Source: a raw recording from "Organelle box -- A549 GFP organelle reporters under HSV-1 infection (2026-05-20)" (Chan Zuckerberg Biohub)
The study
Live A549 human lung adenocarcinoma cells, each well carrying one GFP-tagged organelle marker, were left uninfected or infected with mCherry-tagged herpes simplex virus 1 (HSV-1) at MOI 3 and imaged on a spinning-disk confocal.

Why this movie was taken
It is one of 16 infected fields filmed with the GOLGA2 marker; 9 uninfected fields (well A2) are the control. The collection records organelle reporters with and without infection; this field was not chosen for what it shows. Four panels show the same field: top left, GFP-GOLGA2 (Golgi apparatus), a maximum projection that may not span the cells' whole depth; top right, label-free phase, one plane; bottom left, viral mCherry, which fills infected cells, one plane; bottom right, Hoechst (DNA), one plane. Scale 0.349 µm per pixel. Only 8 frames, at 0, 3, 6, 9, 12, 15, 18 and 21 h after virus was added; cells can move, divide or detach unseen between frames. Contrast is fixed, fluorescence has gamma 0.7 and the brightest parts can saturate. Bleaching, drift and focus are uncorrected. Fields of one well may overlap and are not independent replicates.

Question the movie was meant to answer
None is stated for this field; in general, do the Golgi marker, cell shape, nuclei and viral mCherry signal change over 21 h after virus addition, and if so when and in which cells?

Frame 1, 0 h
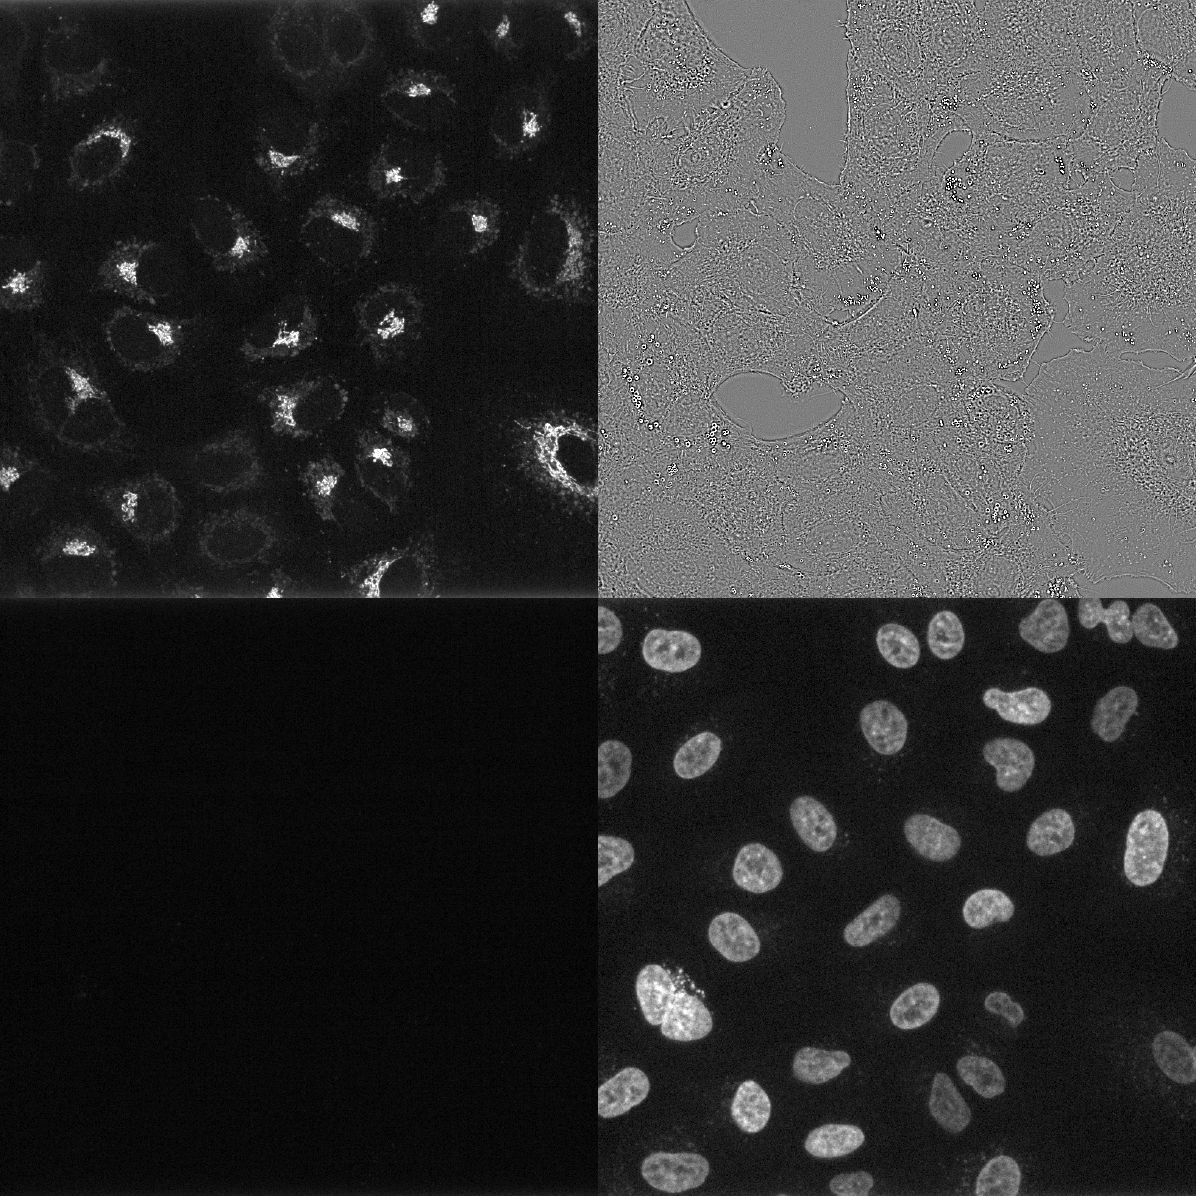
These A549 lung epithelial cells are at the uninfected baseline: virus has just been added, and no cell yet shows mCherry above background. Absence of signal says only that viral reporter expression has not built up; particles could already be binding or entering.

GOLGA2 (GM130) is a cis-Golgi matrix protein that helps tether incoming vesicles and link stacks into a ribbon, which microtubules and dynein normally gather near the centrosome. Most cells show that arrangement, a compact cluster on one side of the nucleus. Some differ already: a large cell at the right edge carries a ribbon curving around its nucleus, and a few have only weak, diffuse perinuclear signal, probably from uneven reporter expression. The cells are flat and spread, joined in a sheet with a few gaps. Hoechst shows mostly smooth oval interphase nuclei with textured chromatin, though several are notched or lobed and one pair abuts, perhaps in a binucleate cell.

The experiment probes how HSV-1 remodels this system. In other work, the virus transcribes and replicates its DNA in the nucleus, then acquires its final envelope from trans-Golgi or endosomal membranes, and Golgi dispersal often follows. Pre-existing irregular Golgi and nuclei therefore cannot be counted as infection effects.

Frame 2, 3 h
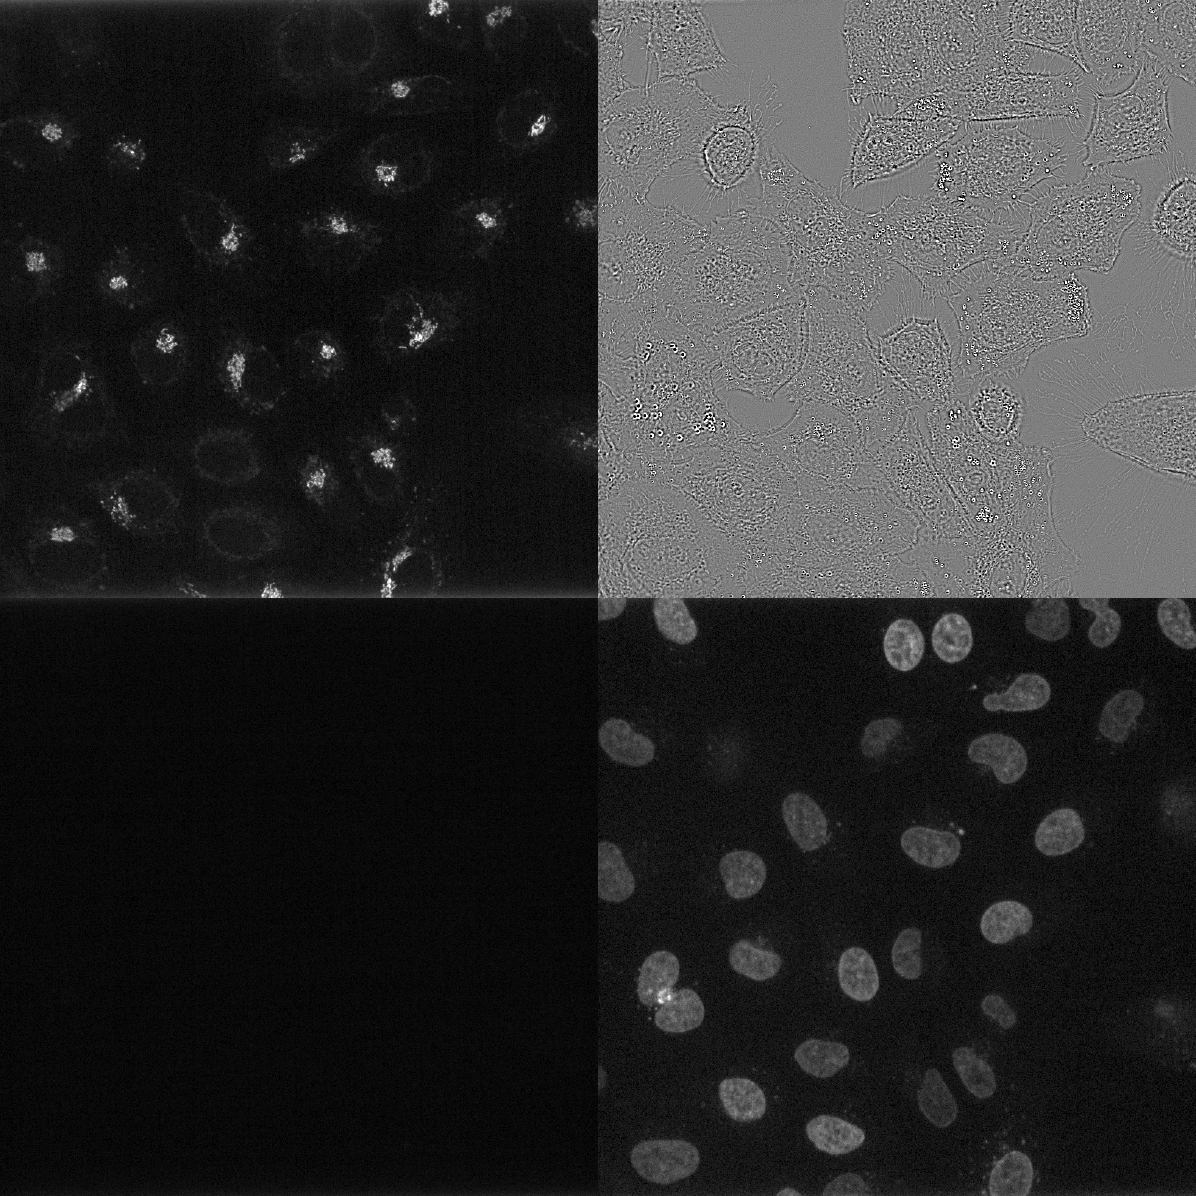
Many cells are pulling in their edges and loosening from the sheet before any viral mCherry is detectable. Margins have withdrawn, leaving straight retraction fibres still attached to the substrate, and the area covered by cells falls from about 88% to 74% of the field, most strongly on the right, where the large spread cell has drawn into a tapered body. Actomyosin contraction combined with weakened adhesion is the probable mechanism. A few cells have rounded. Two, at the upper left and right edge, have blurred nuclei, probably because they rose out of the Hoechst plane, but their Golgi remains clustered, which argues against mitotic rounding.

In several contracting cells GOLGA2 now occupies a tighter cluster, and the right-edge ribbons have lost their broad spread. This fits the Golgi following cell shape rather than dispersing. Uninfected fields spread over these same hours, so imaging alone does not cause the contraction. Two other infected fields kept their coverage at 3 h, however, so a very early viral effect and a local stress both remain possible. Nuclear Hoechst has roughly halved and chromatin looks smoother; uninfected nuclei dim too, but less, so bleaching may explain only part.

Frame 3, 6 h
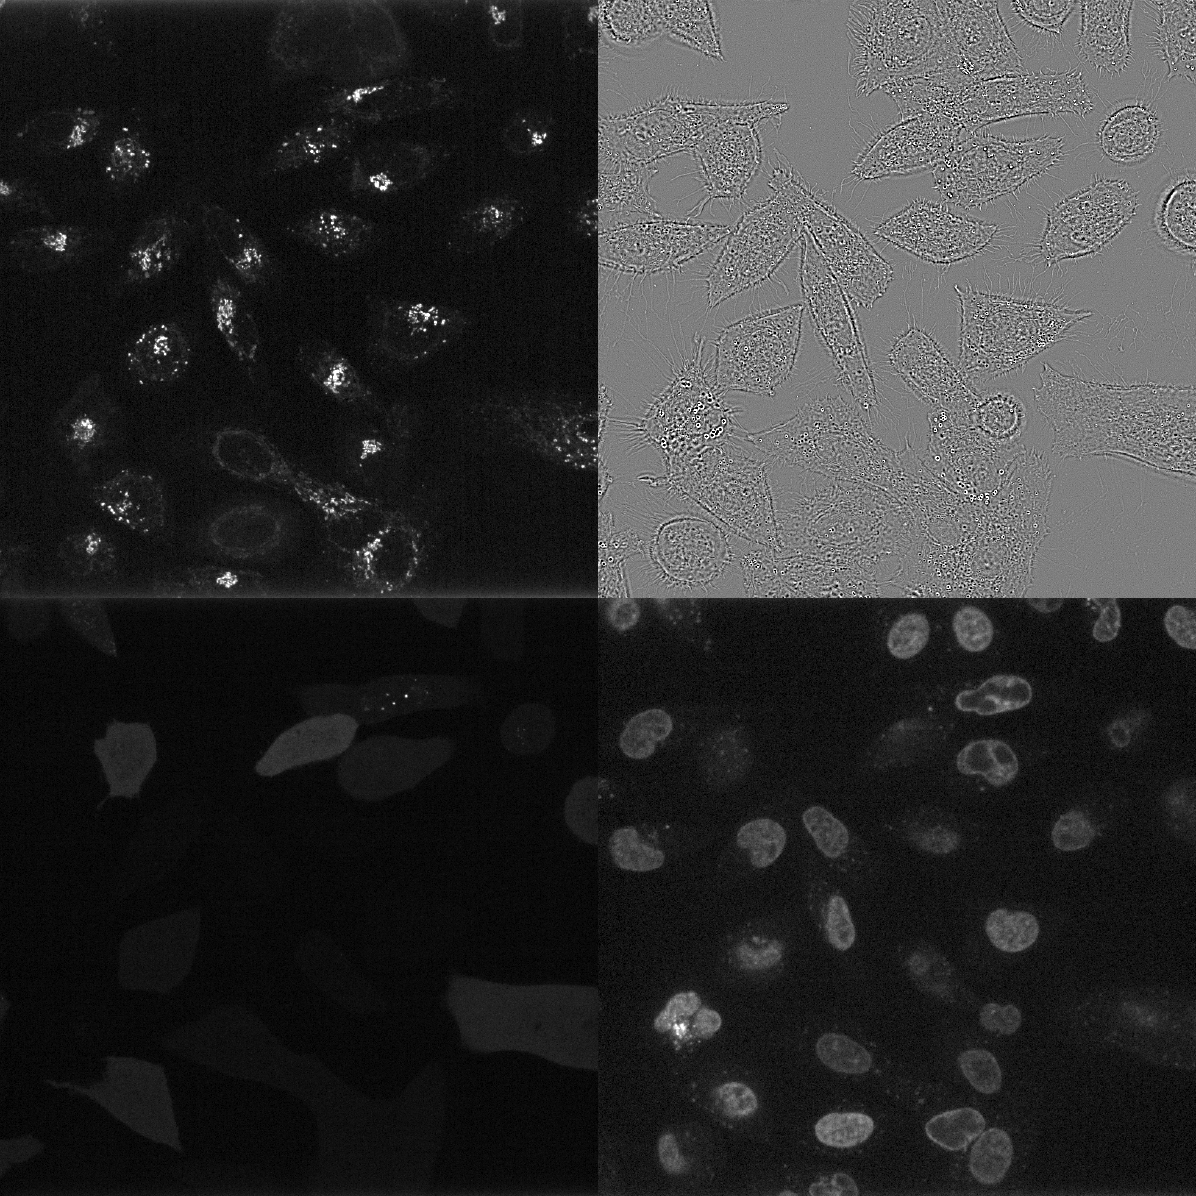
Viral gene expression has become detectable, and in a few cells the nucleus is being reorganised. mCherry fills a subset of cells at very different levels, so infection is advancing asynchronously; one elongated upper cell also carries bright puncta of uncertain identity. In that cell and its mCherry-positive neighbour below, Hoechst-poor cavities push host chromatin to the nuclear rim and into strands. These are probably expanding viral replication compartments, as known from other HSV-1 work [PMC6832731].

The Golgi is now breaking up: many compact GOLGA2 clusters have become scattered puncta, most widely in the mCherry-positive right-edge cell. Some mCherry-undetectable cells show this too, while the cell with obvious nuclear cavities keeps a fairly compact Golgi, so the steps are not tightly coupled. Golgi in uninfected fields stay compact, so infection is the likely cause and the reporter probably lags.

The sheet has separated into tapered or angular cells, though the right-edge cell and the rounded upper-left cell have spread again, both expressing mCherry. At the bottom, faint mCherry is even around three nuclei that at 3 h lay in cells with visible borders and unequal GOLGA2. Virus-induced fusion within this interval is probable, but the merging itself fell between frames.

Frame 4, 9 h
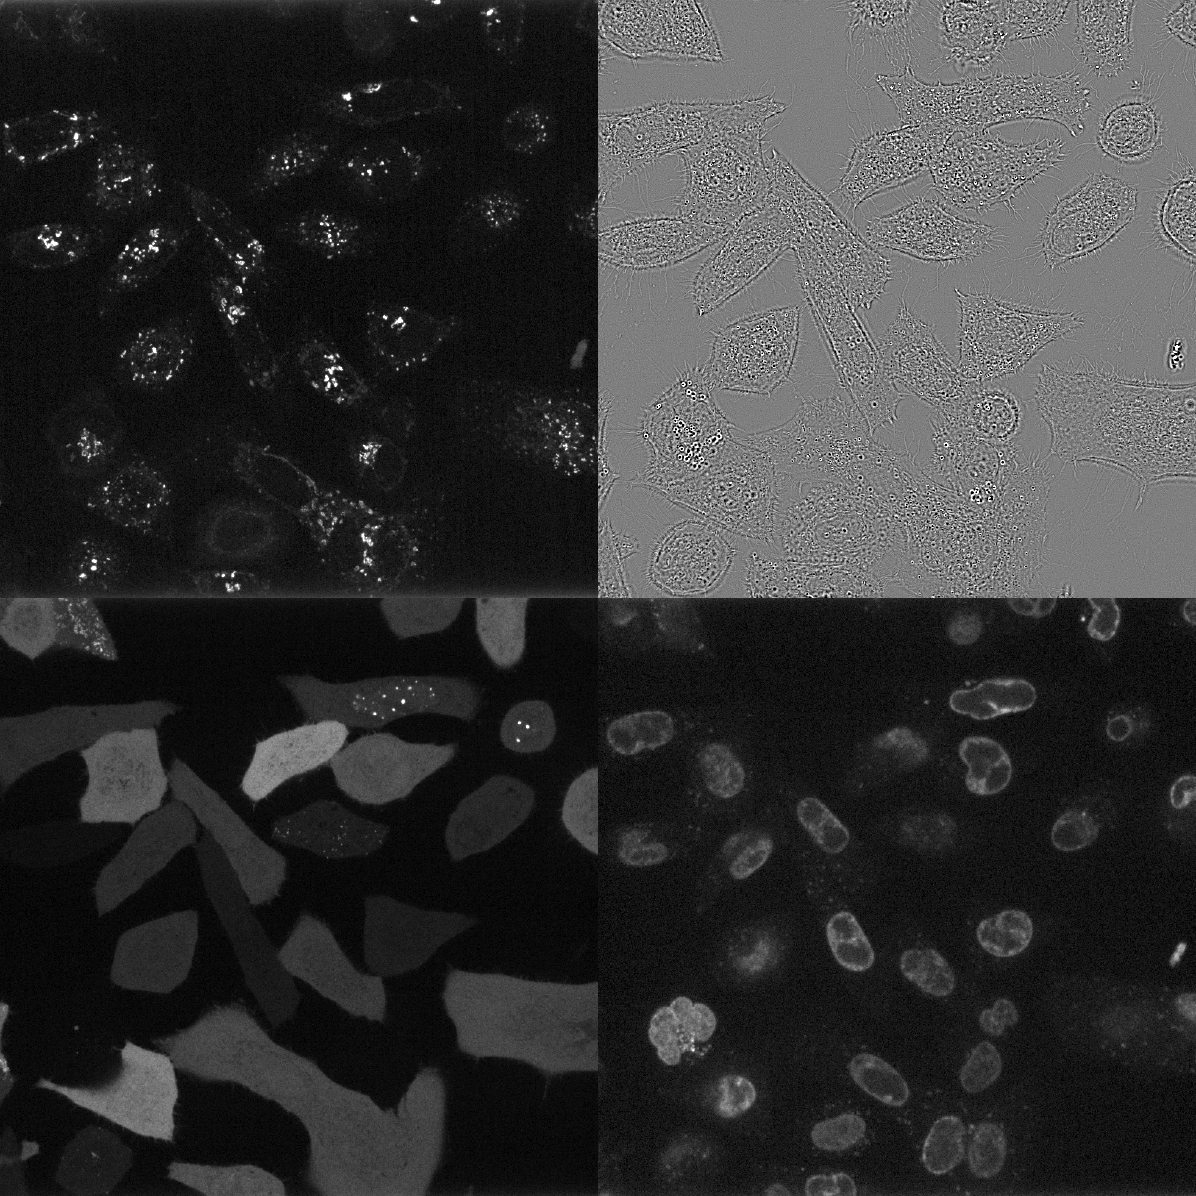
Viral expression has spread to most cells over these three hours and risen in the early expressers, though levels still differ widely and a few lower cells remain undetectable. The puncta in the elongated upper cell have multiplied and lie within its nuclear outline; the round right-hand cell has them over its nucleus too. Nuclear viral assemblies are plausible, but the finer specks scattered through the central cell and the extranuclear ones at the upper left may be something else.

Nuclear reorganisation has also spread: several more nuclei show Hoechst-poor cavities and chromatin at the rim, including one in a slender, faintly mCherry-positive cell. This fits growing replication compartments and shows that reporter level is a poor clock.

The cell that kept a compact Golgi despite nuclear cavities has now scattered its GOLGA2, as has the round cell, probably through loss of ribbon linkage or microtubule anchoring. The elongated upper cell still holds clusters. Meanwhile, several cells have spread rather than contracted further.

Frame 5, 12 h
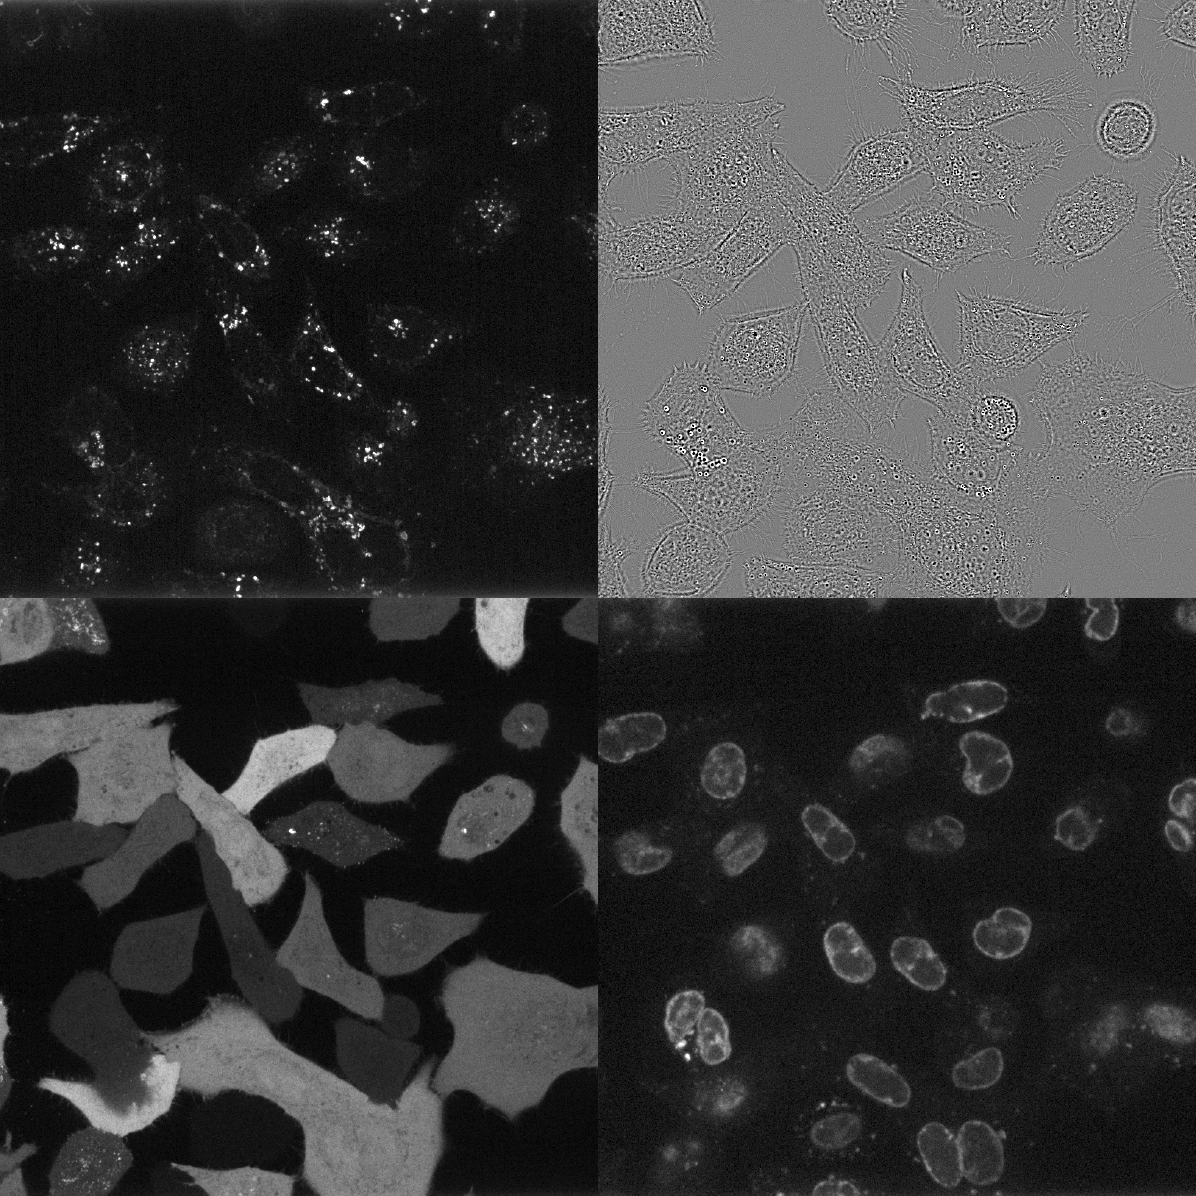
Viral expression has reached nearly every cell: mCherry now shows in the lower-left cell with the paired, lobed nuclei and in the round lower cell and its neighbour, with one bottom cell still barely detectable. The late cells could be slow primary infections or infected by spread. The expressing right-hand oval cell has brightened strongly, and round mCherry-excluding vacuoles have appeared in it.

The large puncta in the elongated upper cell have given way to faint specks. Its nucleus stays sharp, so focus alone is unlikely; these assemblies are probably transient, not steadily accumulating capsids. The round right-hand cell has kept a smaller central group, so the loss is not general.

More nuclei now have chromatin pressed to a thin rim, including the paired nuclei at the bottom, consistent with expanding replication compartments. In the lower-left cell the lobed mass now resolves as two nuclei, each with a bright rim and internal cavities, so it is joining the same course. That pair, with DNA specks beside it, was already present at 0 h, so neither is a sign of degeneration.

GOLGA2 has dispersed along the tapering lower-central cell, yet the triangular cell beside it still holds a cluster. The elongated upper cell has narrowed, leaving retraction fibres, while the right-edge cell keeps spreading.

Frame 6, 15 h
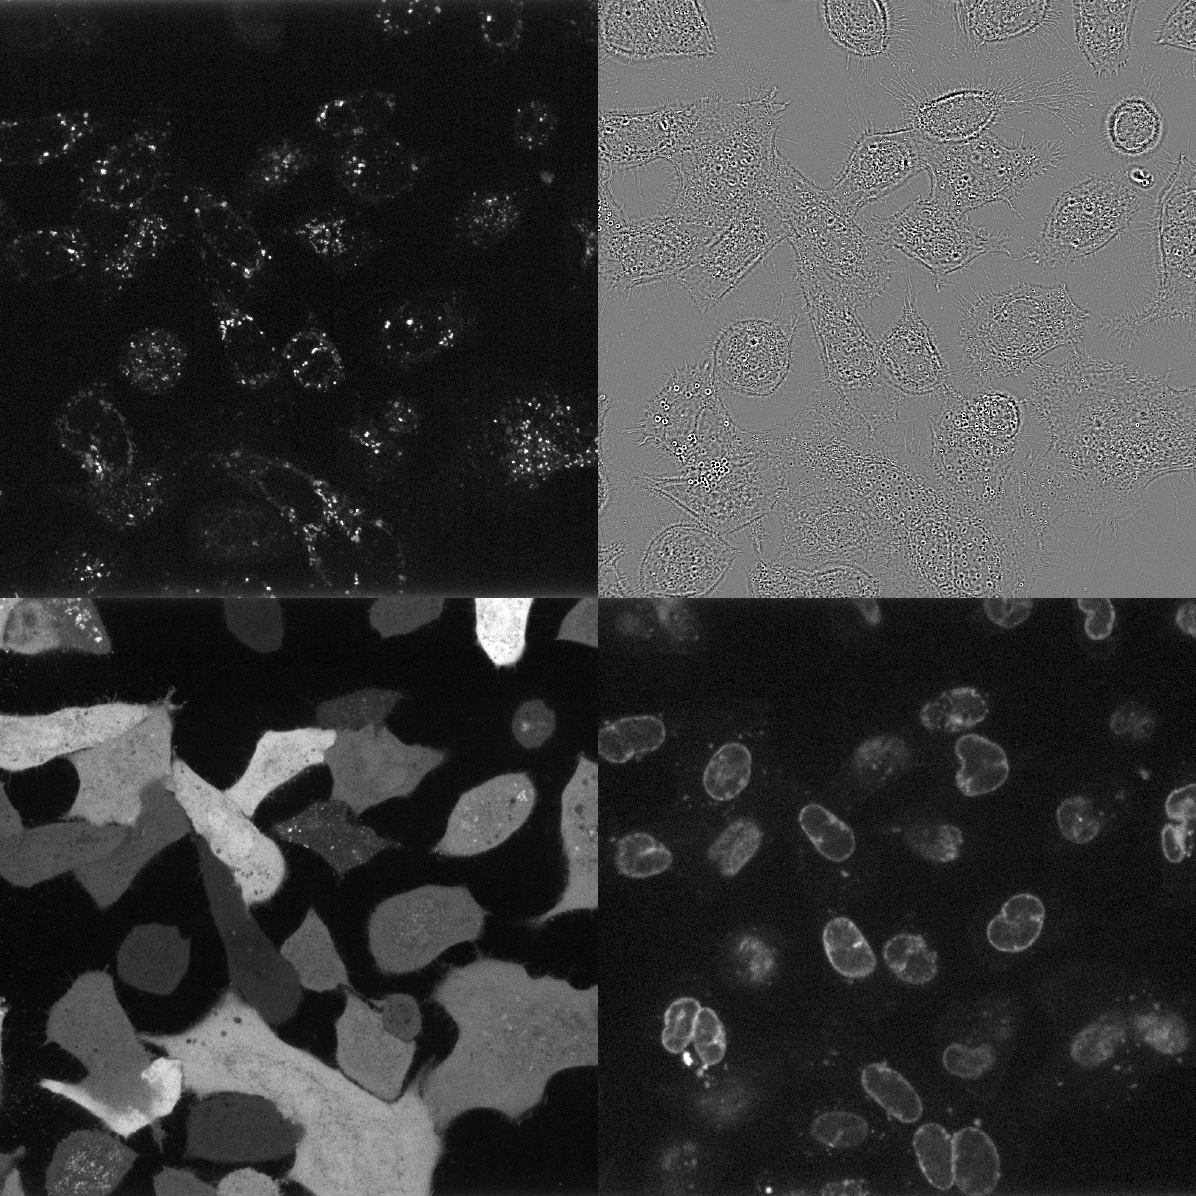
The late-expressing cells are catching up: mCherry has risen steeply in the lower-left cell with paired nuclei and in the polygonal cell beside the small round one, and it is now clear in the bottom cell and a top-edge cell that was barely detectable. Among early expressers, the slender and lower-central cells have levelled off, while several bright ones rose by another third to a half. The spread therefore reflects both start time and expression rate; in other work, HSV-1 onset varied by more than 3 h between cells given virus together [PMC5671993].

GOLGA2 fragmentation is reaching the holdouts. The triangular cell's cluster has split into bright clumps on opposite sides of its nucleus as the cell broadened into an oval, probably through further loss of ribbon linkage. The lower-central cell instead withdrew its long tail, and its scattered puncta now ring a lobed, clumpy nucleus. The dim, speckled central cell is an exception, its GOLGA2 puncta beginning to link into a mesh.

The elongated upper cell has shortened, leaving retraction fibres; its low, slightly falling mCherry and coarser chromatin may mean failing health. Vacuoles are fewer in the right-hand oval cell, which has gained bright mCherry puncta, possibly viral or endolysosomal.

